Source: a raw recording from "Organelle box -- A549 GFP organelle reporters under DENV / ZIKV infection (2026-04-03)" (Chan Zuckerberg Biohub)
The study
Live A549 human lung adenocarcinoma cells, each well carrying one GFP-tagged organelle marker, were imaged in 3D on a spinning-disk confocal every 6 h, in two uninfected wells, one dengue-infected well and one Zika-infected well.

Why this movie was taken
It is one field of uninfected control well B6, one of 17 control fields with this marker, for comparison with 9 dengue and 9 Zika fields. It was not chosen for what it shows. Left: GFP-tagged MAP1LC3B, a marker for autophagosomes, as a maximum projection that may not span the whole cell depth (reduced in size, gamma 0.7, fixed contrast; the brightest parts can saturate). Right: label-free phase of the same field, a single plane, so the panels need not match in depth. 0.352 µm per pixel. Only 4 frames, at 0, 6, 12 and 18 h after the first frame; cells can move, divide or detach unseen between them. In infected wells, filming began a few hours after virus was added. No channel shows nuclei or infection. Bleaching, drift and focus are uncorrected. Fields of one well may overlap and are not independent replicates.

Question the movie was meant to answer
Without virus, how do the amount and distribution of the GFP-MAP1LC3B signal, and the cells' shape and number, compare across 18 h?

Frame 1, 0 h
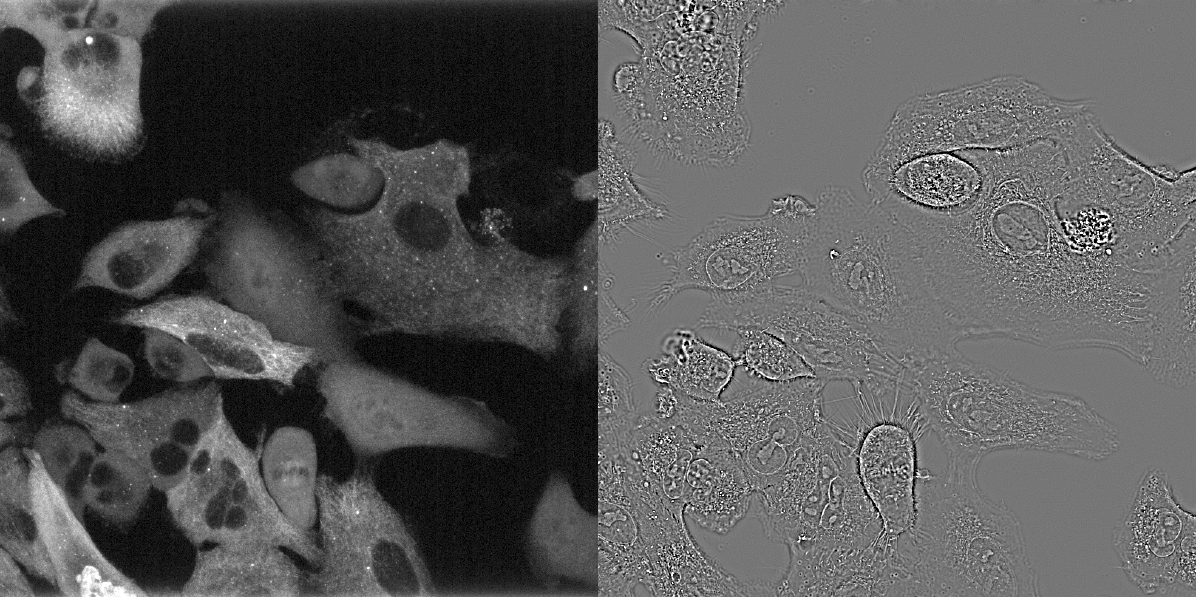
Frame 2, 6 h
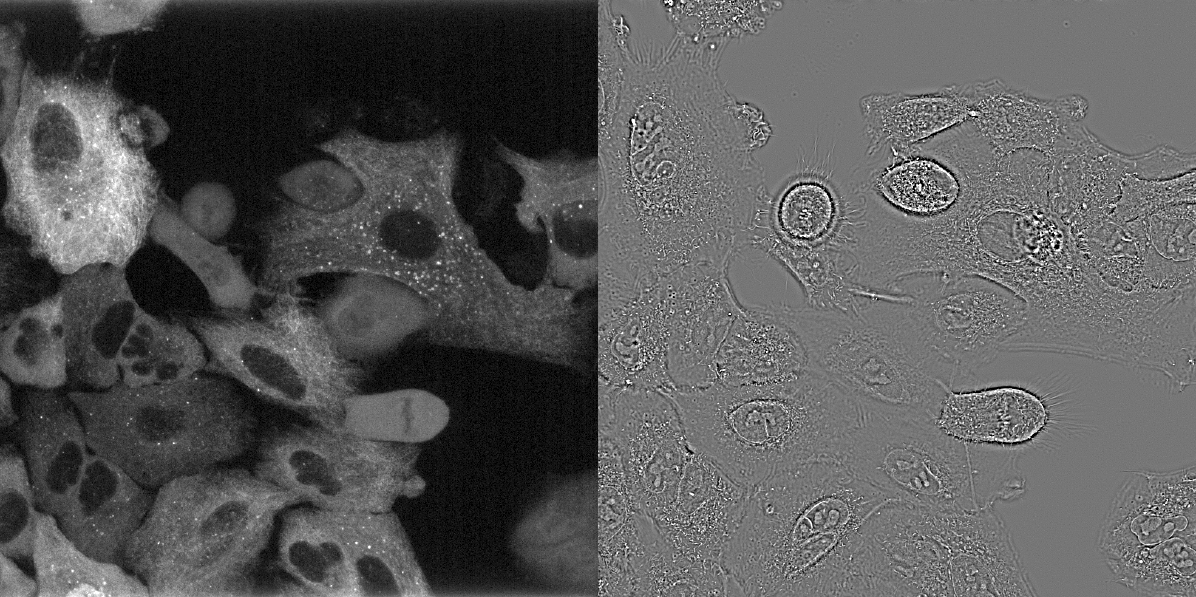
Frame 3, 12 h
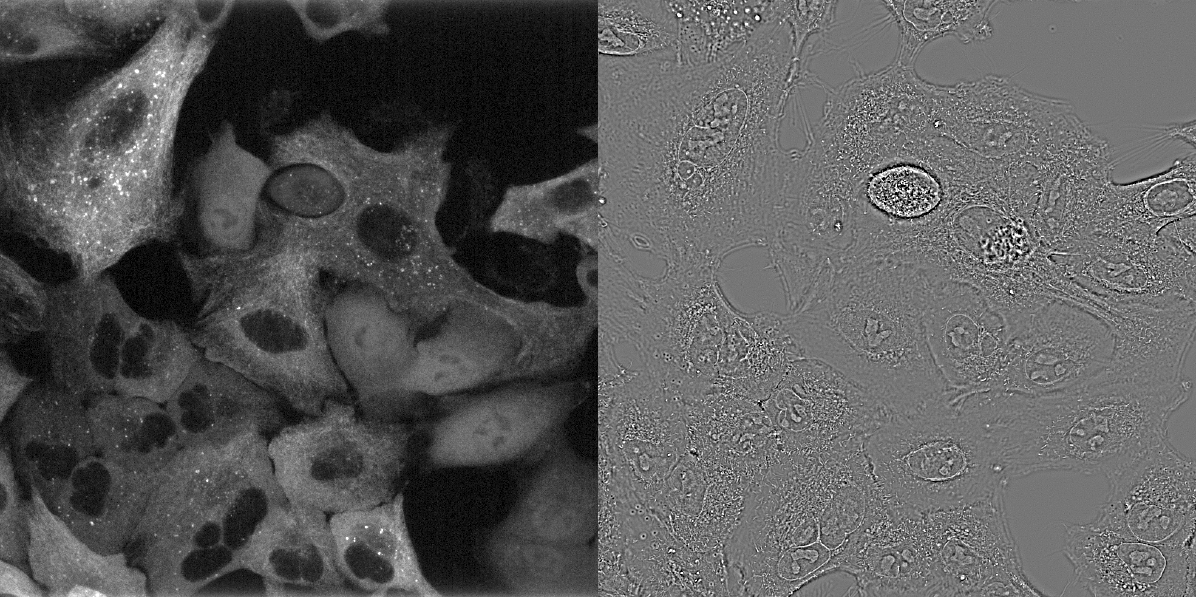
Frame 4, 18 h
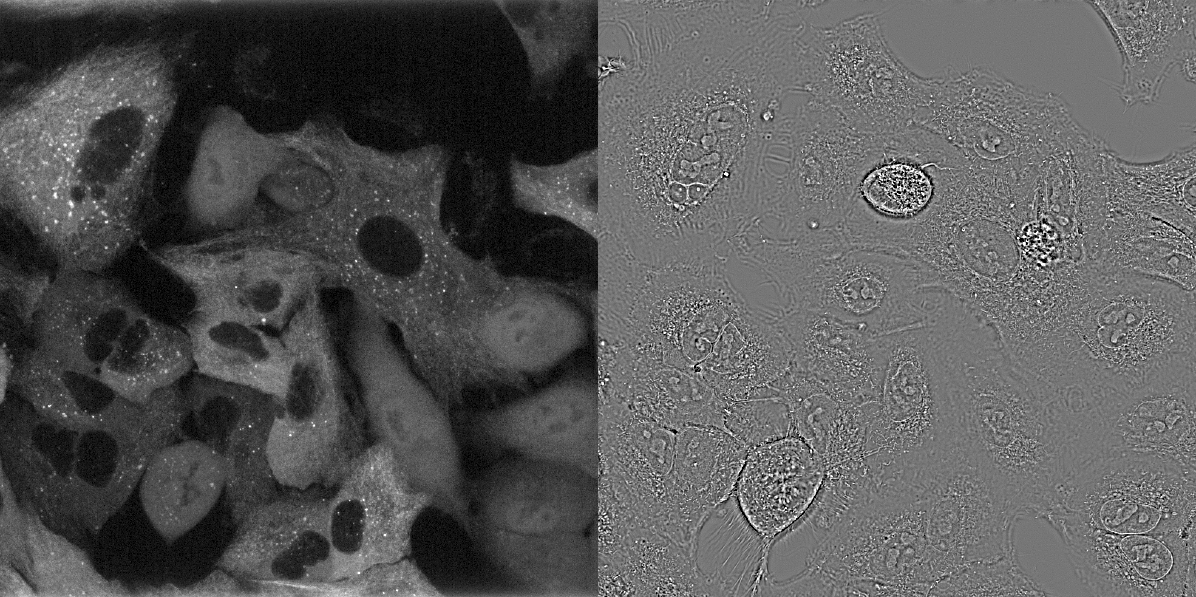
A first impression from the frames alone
A subset of cells has smooth LC3B without obvious puncta and nuclear signal close to cytoplasmic. These cells keep a uniform GFP signal with nuclei nearly as bright as the cytoplasm and dark nucleoli, while neighbours in the same field exclude LC3B from the nucleus and carry puncta or filaments. The pattern persists through 18 h, and flat smooth cells surround the site of the 6 h plated cell afterwards, which fits a heritable state. Possible causes are low autophagy, a cleaved or lipidation-deficient reporter, free GFP, or altered nuclear transport of LC3B. If the reporter is faulty in these cells, field averages would mix responsive and unresponsive cells and blunt any virus comparison. Cause and inheritance are inferred.

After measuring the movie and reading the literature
Some "LC3" cells glow like plain GFP
In one uninfected field, about four to six cells at a time carry the green autophagy reporter's glow evenly through nucleus and cytoplasm with few or no bright dots, while neighbours keep it out of the nucleus; a faulty or truncated tag in a small clone would explain this, but that cause was not tested.

The cause of this pattern cannot be tested here: there is no blot, sequence, FRAP, drug or continuous tracking. The pattern itself is real.

In one uninfected field about four to six cells at a time show even GFP, nuclei about as bright as the cytoplasm or brighter, and dark nucleoli. All 16 smooth cell-frames have a nucleus-to-cytoplasm ratio of 0.91 or more, median 1.26; 33 of 34 others lie at 0.13-0.39 at matched brightness. The remaining one has overlapping nuclei and is intermediate, as is one rounded cell lying over others. Cells were sorted by eye and ROIs were not blinded, so the gap is partly built in. A smooth pair and a punctate neighbour each kept their state through all four frames.

The lack of puncta is weaker. Larger smooth patches hold 0-1 detected spots, but only about half of injected puncta were recovered; 4 of 16 smooth ROIs had a spot and 5 of 34 ordinary ones had none. Fine texture is lower in smooth cells, 0.038 against 0.069, with overlap. One plated cell at 0 h has bright bands beside its chromosomes and the plated cell at 6 h does not, so the reporter may fail to bind the spindle in the latter; this is one cell each.

Could the display have made it? A maximum projection raises the ratio where cytoplasm overlies the nucleus, so absolute values are unreliable. It does not readily explain touching flat cells at 0.2 and 1.2 in one frame. Bleaching and saturation cannot either.

In five other fields no clear patch was seen. Of 133 nuclei placed at 18 h none was smooth, though points were placed on dark nuclei and so could miss such cells. A dim area in a Zika field may be a weak repeat.

The likeliest cause, inferred at about 0.6, is a small clone with GFP not joined to working LC3B. Free EGFP is even between compartments in PMC2843706, but so, or more nuclear, are intact and lipidation-defective EGFP-LC3 there, so those rivals stay open. Few puncta alone do not bring nuclear signal, which argues against low autophagy as sole cause. Inheritance is compatible with one plated cell and nothing more.

Nothing in the record describes this. What is left as new is a local, stable patch in this line: a quality-control point, best handled by excluding such cells before counting puncta in this field. Any effect on well averages was not measured.

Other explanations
1. Full-length, lipidation-defective LC3B reporter or conjugation-defective cell: about 0.12. For: few puncta; G120A is nuclear in PMC2843706. Against: does not by itself explain low filament texture.
2. Intact reporter with altered nuclear transport or lost cytoplasmic/microtubule anchoring: about 0.12. For: PMC2843706 shows N/C depends on cytoplasmic protein interactions. Against: must persist for 18 h and change several features at once.
3. Cells from another GFP line: about 0.06. Not testable; only this marker can be opened.
4. Projection, thickness or focus: about 0.06. For: the rounded overlying cell reads 0.76-1.03, and a projection adds cytoplasm above and below the nucleus. Against: flat smooth cells, nuclei visible in phase, touching neighbours at about 0.2 in the same frame.
5. Low autophagy alone: about 0.04. Against: 5 of 34 ordinary cell-frames had no detected spots in their ROI, yet their N/C was 0.13-0.27, so few puncta does not entail nuclear signal.
6. Bleaching, saturation, splicing: rejected; the difference exists within single frames at mid grey levels.

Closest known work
PMC2843706 (opened, passages), the nearest. Same: GFP-LC3 variants and free EGFP diffuse in nucleus and cytoplasm; its NES mutant gave mostly diffuse and fewer punctate cells in one transfection. Differs: transient COS-7 and stable HeLa; not a standing subset of an A549 line; there nuclear signal is usual, whereas here the ordinary cells exclude it. Left as new: only that a local, 18 h-stable patch of this pattern occurs in this reporter line.
PMC6018519 (opened, passages): compounds that change nuclear LC3B localisation; drug effect, not a standing subset.
PMC13622259 (not opened, abstract): nuclear GFP-LC3 interactome in trabecular meshwork cells.
PMC12294389 (not opened, abstract): false nuclear LC3 antibody staining in HSV-1 infection.
PMC9385206 (not opened, abstract): GFP is efficiently degraded in mammalian lysosomes, which argues against free GFP arising from high flux.

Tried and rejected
Smoothness of a mitotic cell as proof of class: rejected; a rounded cell in A6 is also smooth. Puncta count as sole criterion: rejected (4 of 16 against 29 of 34 with spots, about half recovery). High N/C readings elsewhere: 7 of 7 misplaced or under puncta. N/C 2.05 and 2.08: ROI errors. Exact lineage: not resolvable at 6 h gaps. Searches on heterogeneity, knock-in mosaicism and ATG deficiency gave no direct match.

